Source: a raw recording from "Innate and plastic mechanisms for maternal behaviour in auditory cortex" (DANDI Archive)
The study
Pups away from the nest emit ultrasonic distress calls, and virgin female mice can learn to retrieve them while co-housed with a mother and litter. The authors image calcium in excitatory or inhibitory neurons of female auditory cortex during tones, pup calls and altered calls, to ask how much call sensitivity is innate and how experience and oxytocin shape it.

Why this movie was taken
It is one of many recordings following co-housed virgins from the naive stage to first retrieval, 24 h and 48 h later. NV36 (C57BL/6) was tested for retrieval every 12 h; this is the 48 h stage. In vivo two-photon imaging, one grey panel: a calcium indicator (type not recorded) in excitatory neurons, brighter as calcium rises with firing. Pitch-shifted versions of a pup call were played; sound times are not stored. The clip is an excerpt, raw frames 713-946 of 980, at 3.9 frames per s (0.256 s apart), lasting 58.62 s. A 5-frame running mean (1.3 s) and slight spatial smoothing blur brief events; fine flicker is photon noise. Motion and bleaching are uncorrected. Contrast is fixed; scale and orientation are not recorded. It was not chosen for its content and may be uneventful.

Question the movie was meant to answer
Does the brightness of excitatory cells change while pitch-shifted calls are played, and if so, in which cells and when?

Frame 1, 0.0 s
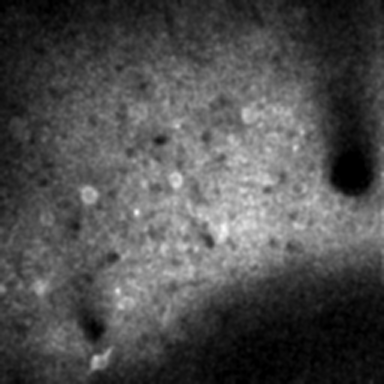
The excitatory neurons of this female's auditory cortex sit in a dense felt of their own dendrites and axons, and that neuropil supplies most of the diffuse calcium signal here. When a neuron fires, voltage-gated channels admit calcium, which the indicator binds within a fraction of a second and releases over roughly a second or more, so a burst should appear as a brief brightening of one soma. In other work, such cells respond sparsely and unreliably to sound, while inhibition and oxytocin adjust their tuning to pup calls. The pitch-shifted calls test whether, 48 h after she first retrieved, her cells tolerate changes in call frequency.

At this moment most somata barely exceed the neuropil, which suggests low resting calcium, though weak expression would look the same. A few stand out as bright rings with dimmer centres, as expected when the indicator fills the cytoplasm but is kept out of the nucleus. A bright, process-bearing cell lies near the tissue's lower edge; its brightness could reflect high expression, raised calcium or poor health. Blood vessels carry no indicator, so the large round void and its shadow are probably a vessel, as is the broad dark region below; small dark spots are probably capillaries or unlabelled cells. One frame cannot separate activity from expression, so this is the baseline.

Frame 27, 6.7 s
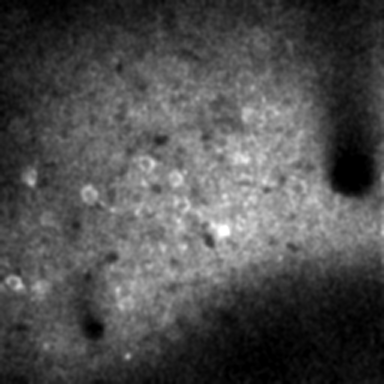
Excitatory neurons are now firing in scattered, staggered bursts rather than brightening as a sheet. The process-bearing cell at the lower edge falls to about a third of its excess brightness within 2 s and is nearly gone by 3 s, so its earlier brightness was mostly a decaying calcium transient, not simply high expression or poor health. A compact spot, too small for a whole soma and probably a dendrite, lights by 1.0 s and decays over about 4 s.

At 3.8-4.4 s six separate profiles, spread from the far left of the tissue to beside the large vessel, light within about half a second; the brightest large one is an elongated profile that then dims. A soma beside a small dark gap rises by 5.6 s and stays bright.

By 6.7 s two ring-shaped somata near the left margin light almost together, while a third, beside the steady small central ring cell, has been rising for about a second and a thin process lights beside the left ring cell. Vessels and steady cells hold their place and look, which argues against a focus shift. Such near-coincidence suggests shared input, perhaps a call or a spontaneous cortical event; without sound times, neither can be assigned.

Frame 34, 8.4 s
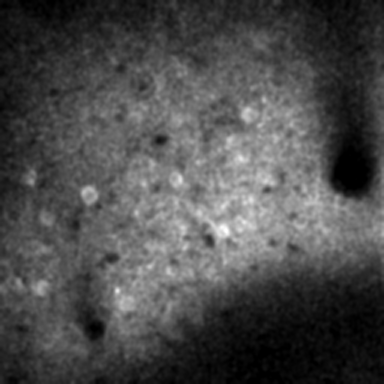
The group of somata that lit together near 6.7 s clears its calcium within about 2 s. The soma beside the small central ring cell fades by 7.7 s, and the left-margin ring shrinks to a faint remnant by 8.4 s. A third, farther up that margin, peaks near 7.4 s and then fades, while the soma beside the dark gap dims but stays bright. Both margin somata rise abruptly and decay with a time constant of about 1 s, the form expected when a short burst admits calcium and pumps then extrude it, with slow release by the indicator adding to the tail.

The unlabelled capillaries and steady ring cells stay in place over these seconds, and the fine texture of the tissue is as repeatable as photon noise allows, so movement is an unlikely cause. Cells far apart in the field therefore probably shared an input or a network event. The soma by the central ring cell began about half a second before the other two, so they need not have fired in the same instant. Nothing ties this to a call.

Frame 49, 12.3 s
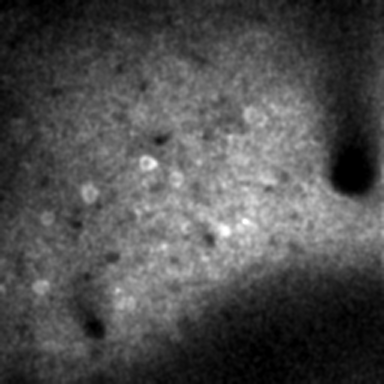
Small groups of excitatory neurites and one soma become active in turn, after a quiet stretch to about 9.7 s. By 10.2 s an elongated profile next to the persistently bright soma lights up, along with a compact spot at that soma's dark gap and another toward the large vessel. They are strongest near 11.0 s; the two spots fade by 11.8 s and the elongated profile more slowly. Their shapes suggest dendrites or grazed cell edges, where spikes or local input admit calcium, and their near-coincidence could reflect shared input.

As these decay, a soma that was only a faint ring at 11.8 s brightens sharply by 12.3 s, its nucleus still dim. It is the same cell, beside the small central ring cell, that lit less strongly near 7 s. Its ring-shaped neighbour and the nearby capillary barely change, favouring a burst in that one cell, although the tissue also drifts slightly sideways from about 11 s. Without sound times, none of this can be called a call response.

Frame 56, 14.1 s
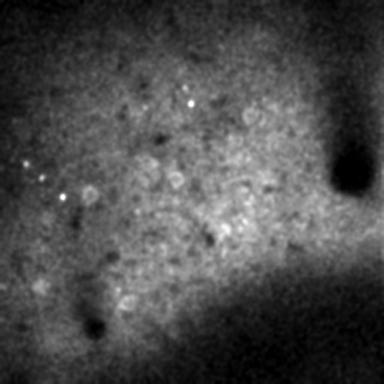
The soma that flared at 12.3 s finishes its burst: it stays bright through about 13.3 s, then falls to about a third of its peak by 14.1 s, its ring-shaped neighbour still clear. That difference favours falling calcium once firing stopped, though a curved dark profile, probably a capillary, becomes clearer from 12.5 s, so the tissue is still shifting slightly.

Meanwhile, far from that cell, small points too compact to be somata light in two aligned sets: a pair by 12.8 s and a row of three by 13.3 s, both sets strong by 13.6 s and holding position to 14.1 s. The points within each set rise within one or two tenths of a second of each other, and the row follows the pair by about half a second. Simultaneous rise at fixed, aligned places suits boutons on a firing axon, or short stretches of one dendrite, with each set perhaps belonging to one neurite. A fluorescent particle drifting along the row should have lit its points one after another. Neither set is an identified call response.

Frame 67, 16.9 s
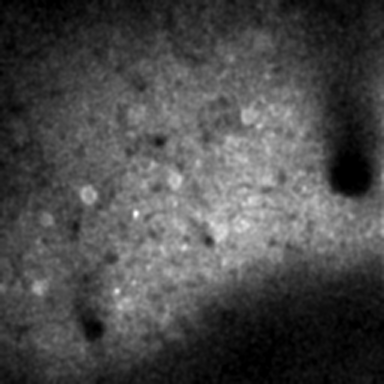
The aligned points lose their light over about a second: the pair is mostly gone by 14.6 s, and the row of three drops to about a third by 15.1 s, with faint remnants at 15.4 s. Allowing for the averaging, the points were on for roughly 1 s, too long for a single-frame flash, and the brightest of the row leaves a short tail. That favours brief calcium entry in boutons or dendrites, where small volumes clear fast, although how sharply the others end leaves the source open.

From about 14.3 to 16 s the tissue also slips. The left ring cell and the one beside the upper-right neuropil brighten, the lower ring cell weakens, a small sideways drift continues, and the slanted capillary's visible channel lengthens. A modest change of optical section would do this; some calcium rise is possible, but several structures changing together point to movement.

A compact paired profile lights from 15.1 to 15.9 s, and another left of centre brightens by 16.9 s, perhaps active dendrites. No call response can be assigned.

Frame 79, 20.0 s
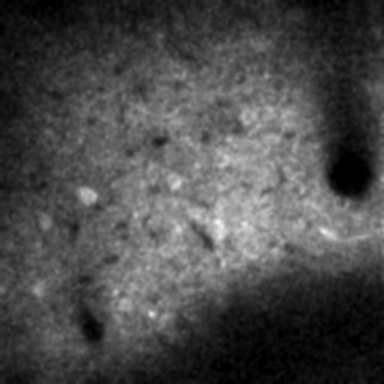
Excitatory firing stays low while the tissue finishes drifting. The persistently bright soma beside the dark gap and the elongated profile next to it brighten slightly by 17.9 s, are strongest around 18.4-18.9 s, and dim by 20.0 s. The rise is much smaller than the elongated profile's near 11 s and close to the noise, so it is weak evidence of shared input, and movement could produce it.

The slanted dark channel beside the soma, longer since about 17 s than before, looks like a capillary now cut more nearly along its length, and the sideways drift is greatest near 20 s. The plane has therefore probably settled slightly away from where it began, a change that needs no calcium.

A short neurite near the lower vessel's edge brightens from 18.4 s and is lost by 20.0 s, when a bright segment with a long curved process appears farther along that edge. Calcium entry or movement into focus could explain either, since they come as the drift peaks. The profile left of centre fades by 18.4 s. None is an identified call response.

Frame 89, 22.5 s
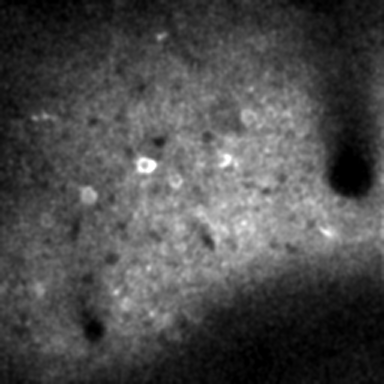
One excitatory neuron begins a strong burst at 22.5 s: its soma, indistinct from neuropil at 22.0 s, becomes a brilliant ring around a dim nucleus. It is the cell that fired at 12.3 s, about 10 s earlier. The small ring cell next to it and a nearby capillary barely change over that step, so calcium entry explains the jump better than movement.

Before this, several separate neurites are active. A compact profile near the upper edge of the tissue flares from 20.5 s, is among the brightest signals so far at 21.2 s, and decays over the next 2-3 s, as calcium clearance would. The curved process by the lower vessel brightens by 20.5 s and fades after 21.5 s. A point below the lower capillaries is bright from 20.0 to 22.0 s. A crescent-shaped profile, probably the edge of a soma, strengthens from 20.5 s; a neighbouring spot joins by 21.2 s but fades first, hinting at separate sources. A beaded row at the left lasts from about 21 to 23 s, compatible with axonal boutons.

The tissue drifts partly back sideways over 20-21.5 s, which could alter faint structures but not produce these strong, staggered signals. None can be matched to a call.

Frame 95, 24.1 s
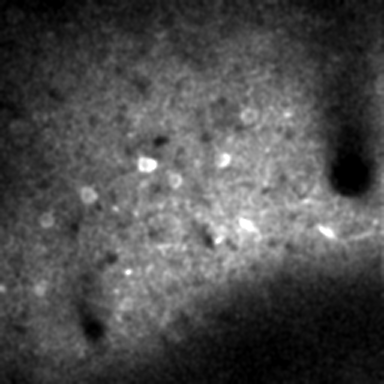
The neuron that lit at 22.5 s carries its burst to a peak: its soma brightens until even the dim nucleus is swamped, from about 23.0 to 23.6 s, then the nucleus reappears by 24.1 s as the signal starts to fall. Light from cytoplasm above and below, plus display saturation, could hide the nucleus without indicator entering it, and saturation also hides the true peak. The adjacent small ring cell changes little, so this remains the clearest single-cell calcium rise here.

As that burst peaks, the elongated profile and the compact spot at the dark gap, the same two that lit together near 11 s, brighten from 23.3-23.6 s and strengthen to 24.1 s. Their second joint appearance suggests parts of one neuron or a common input. The segment beside the lower vessel and its curved process return over the same period, with a separate spot farther left. The tissue keeps its structure through these frames, so calcium entry is the likelier cause. The beaded row fades by 23.3 s. None can be assigned to a call.

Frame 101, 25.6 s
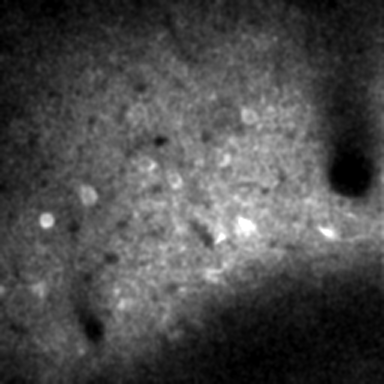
One excitatory neuron finishes its burst as another starts one. The soma that peaked near 23.6 s declines steadily to a weak ring by 25.6 s, as expected when calcium is cleared after firing, while the small ring cell beside it stays clear. A ring cell at the far left, faint at 24.1 s, brightens from 24.3 s, peaks around 25.1-25.3 s and begins to dim by 25.6 s; its nucleus is hidden at the peak, probably by out-of-focus cytoplasm and saturation.

The elongated profile keeps brightening and broadens into a soma-sized body with a pointed end by 25.6 s. It is a neighbour of the soma at the slanted capillary, not that soma, which stays dim. The compact spot at the capillary stays lit with it. The surrounding tissue does not change measurably, so this is probably sustained calcium entry in that neighbouring cell and a process near it rather than a depth slip. A compact spot left of the lower vessel disappears by 24.8 s. The handover between somata cannot be tied to calls.

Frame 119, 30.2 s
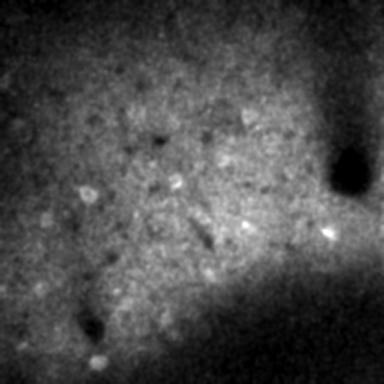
Two excitatory neurons along the lower edge of the tissue fire almost together. By 26.4 s one beside the lower vessel lights in its soma and two processes, while a second, far to its left, appears as a ring with a short process, brightest at 27.1 s. The second is the process-bearing cell that was fading when the excerpt began, now active again. Several fine neurites light in the same second, so a common input or network event is likely. Calcium filling both soma and process suits spikes invading dendrites, where they open calcium channels. Both fade over the next 3 s, the processes first, and the somata keep roughly half their signal at 30.2 s; slow clearance or continued firing would fit.

The far-left soma's burst decays to a faint trace by about 28 s. The soma-sized neighbour of the capillary-side cell shrinks to a small spot by 28.4 s as its calcium falls. The segment by the lower vessel dips near 27.1 s, then returns brighter, which fits a second calcium entry because the tissue pattern holds steady. None is an identified call response.

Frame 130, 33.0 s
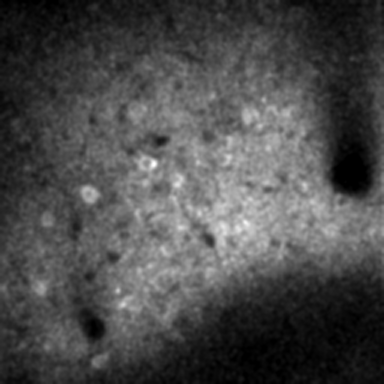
The excitatory neuron beside the small central ring cell fires again: its soma is indistinct at 32.0 s, a faint ring by 32.5 s and bright around a dark nucleus by 33.0 s. This is the cell that fired at 12.3 and 22.5 s, and the steps between onsets are now 10.1 and 10.1-10.3 s. In other recordings of this mouse, a soma at the matching place brightens at about the same interval, and in another mouse hearing the same kind of sounds the whole neuropil pulses every 10.2 s. The regularity therefore probably reflects the sound schedule, although its times are not stored. The weaker rise this time would fit a less effective pitch or ordinary response variability.

Just before, two compact points near the central ring cell light at about 31.1-31.3 s and decline through 32.5 s. Their sudden rise and short decaying tails, with time constants of about 1 and 0.4 s, suit calcium in boutons or a dendrite. The segment beside the lower vessel fades steadily over about 1.5 s, and the lower-edge soma continues to dim, consistent with calcium clearance.

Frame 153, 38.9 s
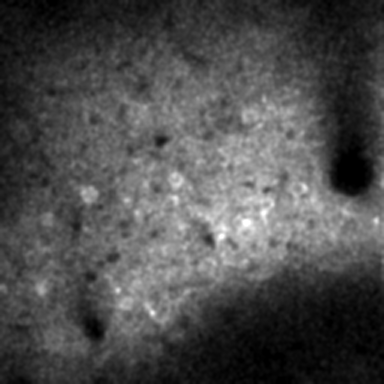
Excitatory activity passes from one short burst to a lull, then to a broader group of neurites. The soma that lit at 33.0 s peaks at about 33.3 s, falls to half by about 34.3 s and is a weak ring by 35.1 s, consistent with calcium clearance after a brief burst. A thin process with a swollen end, just below the central ring cell, flares at 33.8-34.3 s and fades through 35.3 s. It is probably a dendrite; the ring cell changes little, so whether the process belongs to it is unclear.

From 35.8 s the small spot left in the neighbour of the capillary-side soma strengthens, peaking near 36.9 s. By 38.9 s it is joined by the compact spot at the capillary, a nearby process, a neurite by the lower vessel and the point below the lower capillaries that was bright near 21 s. The neighbour and the capillary spot have now brightened together three times, near 11, 24 and 37-39 s, which suggests a shared input or a common parent cell. The tissue holds its structure while they brighten, favouring calcium entry over movement. No call can be assigned.

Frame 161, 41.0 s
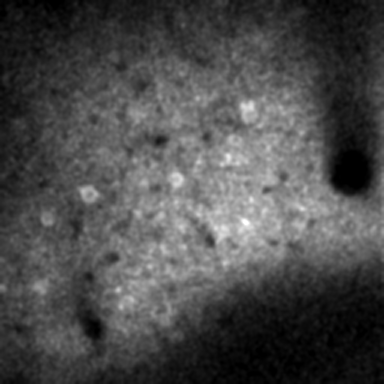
The joint activity of the neurites ends, and one soma and a few fine structures then show modest calcium rises. From 39.2 to 39.9 s the neighbour of the capillary-side soma, its nearby process and the spot at the capillary dim together, as expected when calcium is cleared after shared activity; the surrounding tissue does not change measurably, so a depth slip is not needed.

A compact bright cluster reappears from 39.4 s at the place of the crescent-shaped profile seen active from 20 to 26 s, so it is probably the same cell edge or neurite becoming active again rather than new tissue in focus. The soma near the upper capillaries brightens mainly along its upper edge after 40.2 s and is strongest at 41.0 s. This rise is small and could be a modest burst or an overlying process.

A point below the large vessel rises from 39.2 s, is strongest near 40.2 s, and declines over about a second. It stays on too long for a single-frame flash and suits calcium entry into a bouton or short dendrite. No call can be assigned.

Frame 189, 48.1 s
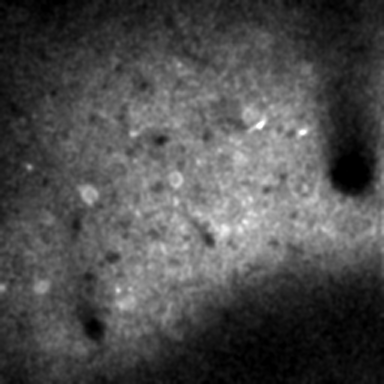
Excitatory activity subsides, then a neurite lights up strongly. The soma near the upper capillaries falls to a dim ring by 43.3 s, consistent with calcium clearance after a small rise, and the compact cluster is nearly gone by 42.2 s. From about 42.3 s the soma beside the central ring cell rises faintly for 1-2 s. This is far weaker than its bursts at 12.3, 22.5 and 32.5 s, but about 10 s after the last, so the roughly 10 s rhythm continues. A thin process near the left capillaries lights from 42.2 to 43.3 s and then decays.

After a lull, two faint points light at 45.1 s, and from 45.8 s a small spot beneath the dim upper soma grows into a brilliant, tapered streak by 48.1 s. This build-up over more than 2 s suits sustained calcium entry into a dendrite. The soma it touches stays dim, so the dendrite probably belongs to another neuron or carries a local signal. By 48.1 s a spot near the large vessel and three fainter profiles join, suggesting shared input. The tissue pattern holds steady, so movement is an unlikely cause. No call can be assigned.

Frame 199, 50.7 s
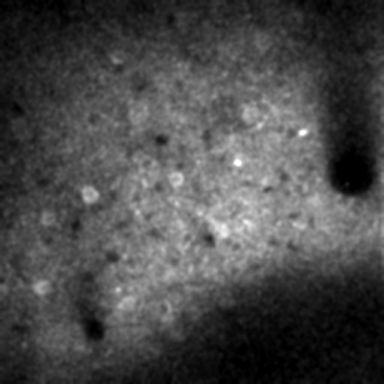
The brightly lit dendrite clears its calcium while two other neurites follow their own time courses. Its thin end is lost by 48.9 s, and its thicker end shrinks to a faint remnant by about 49.9 s. In other neurons, thin processes clear fastest because they have more membrane per volume. The spot near the large vessel, which lit last, strengthens until about 49.2 s and stays bright as the streak fades, so the two probably have separate sources. The fainter profiles that joined at 48.1 s are gone by about 49.5 s.

A compact spot between the central ring cell and the large vessel lights at about 49.5 s, is brightest around 49.9-50.4 s and remains at 50.7 s. Its abrupt rise, with no measurable change in the tissue around it, favours calcium entry into a dendrite over movement into focus. The soma beside the slanted capillary is slightly brighter, a change too small to separate from noise. No call can be assigned.

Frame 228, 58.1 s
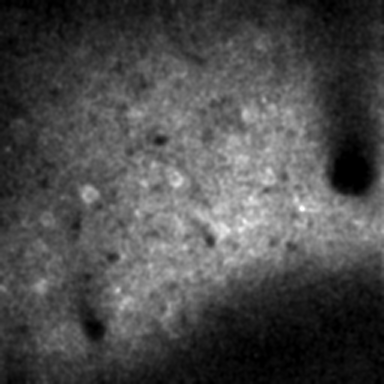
Excitatory activity stays sparse, but the neuron with the regular rhythm fires once more. The spot between the central ring cell and the large vessel is gone by 52.0 s, while the spot beside that vessel leaves a remnant until then and is lost by 53.2 s, as calcium clearance would predict.

From about 53.1 s the ring beside the central ring cell brightens, peaks near 53.8 s and fades by 55.5 s. This is the soma that burst at 12.3, 22.5 and 32.5 s and rose faintly at 42.3 s, so its onsets keep an interval of about 10.2 s, with only a weaker early rise near 6-7 s off that schedule. Such regularity suggests a repeated sound, although sound times are not stored. At 52.5-53.5 s a ring cell at the lower left brightens modestly, and a compact spot near the upper dark capillary rises abruptly and decays quickly, perhaps a small dendrite or bouton.

A lull follows. By 58.1 s a point with a short process lights below the large vessel, at the place that was active near 40 s; a fixed structure reactivating suits a dendrite or bouton.

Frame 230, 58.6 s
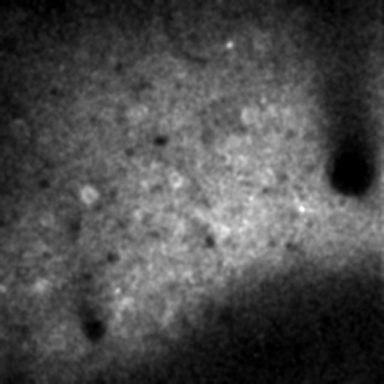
The excitatory neurons end the excerpt in near-lull, with no soma starting a clear burst. One compact point near the upper edge of the tissue, beside the curved dark capillary, appears by 58.4 s and is stronger at 58.6 s. It is too small for a soma, so it could be a bouton or short dendrite filling with calcium, or a brief flash spread by averaging; its decay, which would help separate these, is not seen. The point below the large vessel stays bright, with its process dimming slightly.

Across the clip, individual cells and neurites change brightness at scattered times. The soma that peaked near 23.6 s stands apart, because it rises again and again at intervals of about 10.2 s. It is the best candidate for a cell driven by the played calls, though without sound times the link stays indirect.

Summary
Excitatory neurons of this auditory cortex fire sparsely. Calcium enters a soma or neurite with spikes and is then cleared over roughly a second or more, so the indicator brightens and fades. Over 58.6 s the neurons and their processes were active at scattered times, never as a sheet, though onsets clustered more than chance predicts, for example at about 4, 6.7, 26 and 48 s. One soma, beside the small central ring cell, behaved differently: it rose strongly near 12.3 and 22.5 s, less at 32.5 and 53.1 s, faintly at 42.3 s and perhaps near 1.2 s, about 10.2 s apart, with one extra rise near 6-7 s. Other cells burst only once or twice: two near the left margin (about 7 s), one at the far left (25.1 s) and two at the lower edge (26.4 s), one of which had been active as the excerpt began. A probable dendrite brightened from 45.8 to 48.1 s. The tissue drifted slightly sideways and probably slipped once in depth, at about 14-16 s; later changes in the capillaries and ring cells are no larger than photon noise.

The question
The movie answers this in part. Individual excitatory cells do change brightness, and one does so on a regular schedule. The soma beside the central ring cell rises every 10.2 s, to within about half a second. In two recordings of this mouse made a day earlier, a soma at the matching place, probably the same cell, rises at about the same interval; in another mouse at the same stage, also hearing pitch-shifted calls, the neuropil and several cells pulse with the same period and nearly the same timing within the recording. This cell is therefore probably driven by the sound schedule, although sound times are not stored and the link is inferred. Its response size varies from cycle to cycle, which could reflect the pitch played, but the pitch order is unknown, so tolerance to frequency changes is untested. No other cell in this clip repeats as convincingly, so those bursts could be spontaneous or occasional responses. Effects of co-housing or oxytocin cannot be judged from one excerpt.

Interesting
1. One soma kept a 10.2 s rhythm while most of its neighbours did not. It could be one of a sparse set of call-responsive cells; in trained mice about 5% of superficial auditory neurons respond reliably to the learned sound (PMC7459331). Confidence is high for the rhythm, moderate for sound locking. Recovered sound times, silent trials and the other frames of the recording would test it, and sorting its responses by pitch would show its tolerance.

2. Profiles far apart lit within about half a second near 4 s, and two margin somata rose together near 7 s, away from the 10.2 s schedule. They could share a spontaneous network event or a later sound in each cycle. Confidence is moderate that they are coordinated, low for the cause. Sound-free recording with movement and arousal tracking would separate these.

3. Two aligned sets of points lit near 13 s, the points of each set rising almost together, stayed in place for about 1 s, and faded by 15.4 s. Boutons on firing axons or parts of one dendrite are likelier than a drifting particle, which should light the points in turn. Confidence is moderate. Faster imaging with a structural marker would show whether each set lies on one neurite.

